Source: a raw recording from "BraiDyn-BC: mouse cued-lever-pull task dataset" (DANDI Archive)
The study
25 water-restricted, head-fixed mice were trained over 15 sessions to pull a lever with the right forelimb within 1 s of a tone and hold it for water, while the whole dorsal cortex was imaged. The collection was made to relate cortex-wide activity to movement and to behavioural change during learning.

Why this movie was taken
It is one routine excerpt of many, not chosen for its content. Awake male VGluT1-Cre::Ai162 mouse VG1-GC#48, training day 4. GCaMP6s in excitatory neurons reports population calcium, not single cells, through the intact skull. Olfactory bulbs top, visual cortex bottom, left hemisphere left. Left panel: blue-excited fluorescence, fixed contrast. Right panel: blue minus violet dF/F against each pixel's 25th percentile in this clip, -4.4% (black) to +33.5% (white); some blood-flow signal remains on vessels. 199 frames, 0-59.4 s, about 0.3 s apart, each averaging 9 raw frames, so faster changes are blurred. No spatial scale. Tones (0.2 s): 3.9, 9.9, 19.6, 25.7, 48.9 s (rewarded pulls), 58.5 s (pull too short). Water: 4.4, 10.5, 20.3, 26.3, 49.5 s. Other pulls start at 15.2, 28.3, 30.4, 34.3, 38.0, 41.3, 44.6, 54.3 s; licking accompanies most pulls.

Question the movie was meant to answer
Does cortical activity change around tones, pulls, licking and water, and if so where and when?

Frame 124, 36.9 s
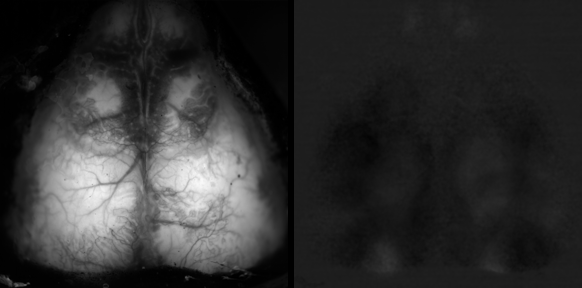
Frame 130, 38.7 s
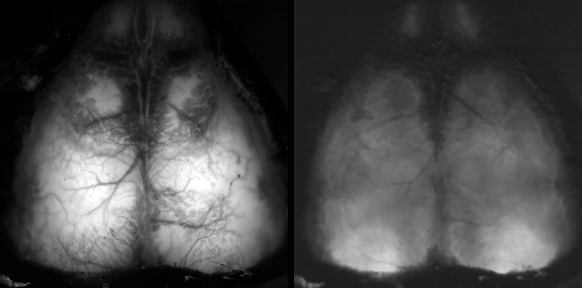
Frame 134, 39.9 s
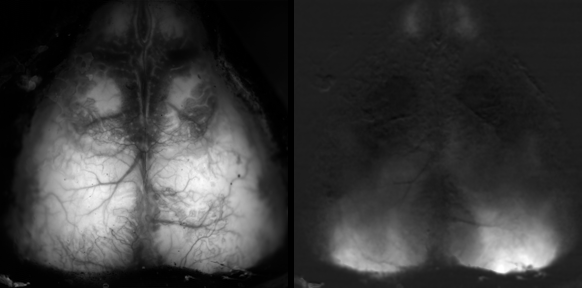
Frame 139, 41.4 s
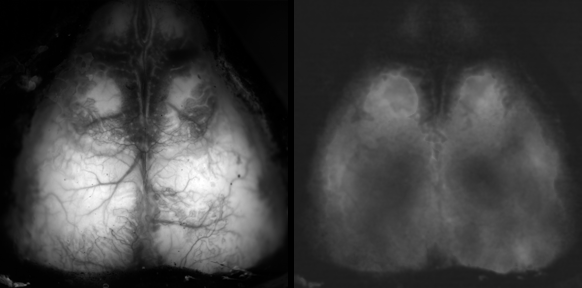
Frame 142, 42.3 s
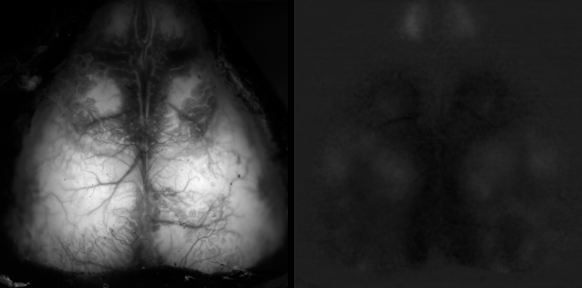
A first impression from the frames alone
An exceptionally large bilateral visual surge after an ordinary unrewarded pull. Seen: after the 38.0 s pull both visual areas jump to bright levels by 38.7 s, pass the display ceiling at 39.0 s and are still bright at 39.9 s, while frontal cortex shuts down. No other visual event in the clip comes close. The notes record ordinary body movement and a short pull. Inference: arousal gain, a visual event, or abnormally synchronous firing. Established: some transgenic lines with broad excitatory GCaMP expression show aberrant large synchronous cortical events, so this should be excluded before calling it physiological. Its spread over about a second and its confinement to visual areas fit a brief epileptiform spike poorly.

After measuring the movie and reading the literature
A one-off, unusually large visual-cortex burst
Once in a minute, just after an unrewarded lever pull, both visual areas of a mouse's cortex brightened for over a second, nearly twice as much as at any other time in the clip; the brightening is real brain activity and looks like an outsized version of this mouse's ordinary visual bursts, but its cause could not be tested.

Eye and face video, unaveraged frames and field potentials were not available, so the cause of this event is untested; what follows establishes that it is real and how unusual it is.

In one of six clips, once, both visual cortices of a mouse surged. After a short unrewarded pull at 38.0 s there was the usual modest cortex-wide rise. Between 38.4 and 38.7 s, with lever released and licking over, visual cortex jumped from about 5% to 20%, peaked near 30% and was at baseline by 40.5 s. The right panel clips, but the left does not in these areas, so the height is measured, not guessed. None of 12 other pulls (8.8 +/- 3.5%, maximum 16.6%) and none of five other clips (maximum 19.8%) comes close. The first reader was right about the surge but not about frontal cortex, which merely returned to baseline.

It is neural. The violet reference recovered from the two panels does not rise; it dips 5% in visual cortex about 0.9 s later, as a blood-flow response would. Off-brain pixels are flat. The image moved 0.15 px, worth about 0.5%. Averaging nine raw frames can only blunt such a peak.

Why it happened is inference. Its map matches the clip's other strong visual frames (median r = 0.85 over 21 frames), and in three of three clips of this mouse visual activity rises with a small front-back image shift (r = 0.47-0.54, event excluded). That suggests bursts tied to posture, face or eye movement, of which this is the largest. Several results count against a simple version: the shift predicts only 15%; an equal shift on day 1 came with 16.7%; the body load sensor was ordinary; and the relation is reversed in one of three other mice. Something further must set the size: visual input, a saccade, arousal, or chance in a heavy tail. Saccades drive mouse V1 even with silenced retinas (PMC9534749).

An epileptiform event is less likely but not excluded. Published ones recur at 0.1-0.5 Hz and are usually weaker in visual cortex (PMC5604087), and the authors report none in these animals, though that figure could not be seen. The 1.4 s width says little, given slow GCaMP6s and frame averaging.

Rarity is also uncertain: it is one of 60 visual peaks in three minutes of this mouse, 2.6 sd out in log prominence, and was picked after the fact. The supported claim is narrow: one large, real visual-cortex burst in one mouse. The remaining frames and videos of this session would decide the rest.

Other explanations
Exclusive shares, all judgement; with the best explanation (60%) they total 100%.
1. A visual stimulus unrelated to movement, or blue light newly reaching the eyes, 15%. For: confined to visual cortex, bilateral, fast onset. Against: task run in darkness, gaps by the eyes sealed; no external light recorded in the image. Not testable here.
2. Arousal gain alone, 8%. Against: frontal and somatosensory cortex show no matching surge. Pupil not tested.
3. Epileptiform event, 10%. For: large, bilateral, an amplitude outlier. Against: single in 60 s whereas published events recur at 0.1-0.5 Hz and are usually lower or absent in visual cortex; the dataset authors report none (figure not seen). Half-width 1.4 s is weak evidence because GCaMP6s decay and 0.3 s averaging lengthen brief events. Not excluded without LFP.
4. Missing-reward response, 4%. Against: 0 of 7 other unrewarded pulls approach it (5.5-16.6%); 5 rewarded pulls give 5.6-12.4%.
5. Light leak, motion or blood-flow artefact, 3%. Against: violet falls and lags; off-brain change 3 counts; motion about 0.5%.

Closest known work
Nearest opened: PMC5604087 (passages read), aberrant cortical events in GCaMP6 mice. Same: large bilateral widefield transients. Differs: brief, recurrent, largest antero-laterally, usually weaker in visual cortex; Slc17a7;Ai95 0/7, Slc17a7;Camk2a-tTA;Ai93 1/5; Ai162 not in the passages read. What is left as new: only one single, slower, visual-area event in a VGluT1-Cre::Ai162 mouse.
PMC9534749 (passages read): saccades drive strong mouse V1 responses even with retinas silenced, via pulvinar. Same: own movement activates V1. Differs: single neurons, no cortex-wide imaging, no lever task.
PMC5883328 (passages read): arousal depolarises then hyperpolarises V1. Differs: voltage imaging, running.
PMC6510533 (abstract only): ongoing activity largely bilateral. Differs: strongest near the midline.

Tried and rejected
Light leak: rejected, violet falls and off-brain is flat. Motion edge effect: rejected, about 0.5%. Display clipping hiding a far larger peak: rejected, regional mean 30%, brightest pixel 41%. Frontal shutdown: rejected, return to baseline. Movement size as full explanation: failed, predicts half the height, and an equal shift on day 1 gave 16.7%. General rule across mice: failed, relation reversed in 1 of 3 other mice. Missing-reward response: not supported. One registration test first crashed and was rerun. Ten searches made; no report of this exact event found.

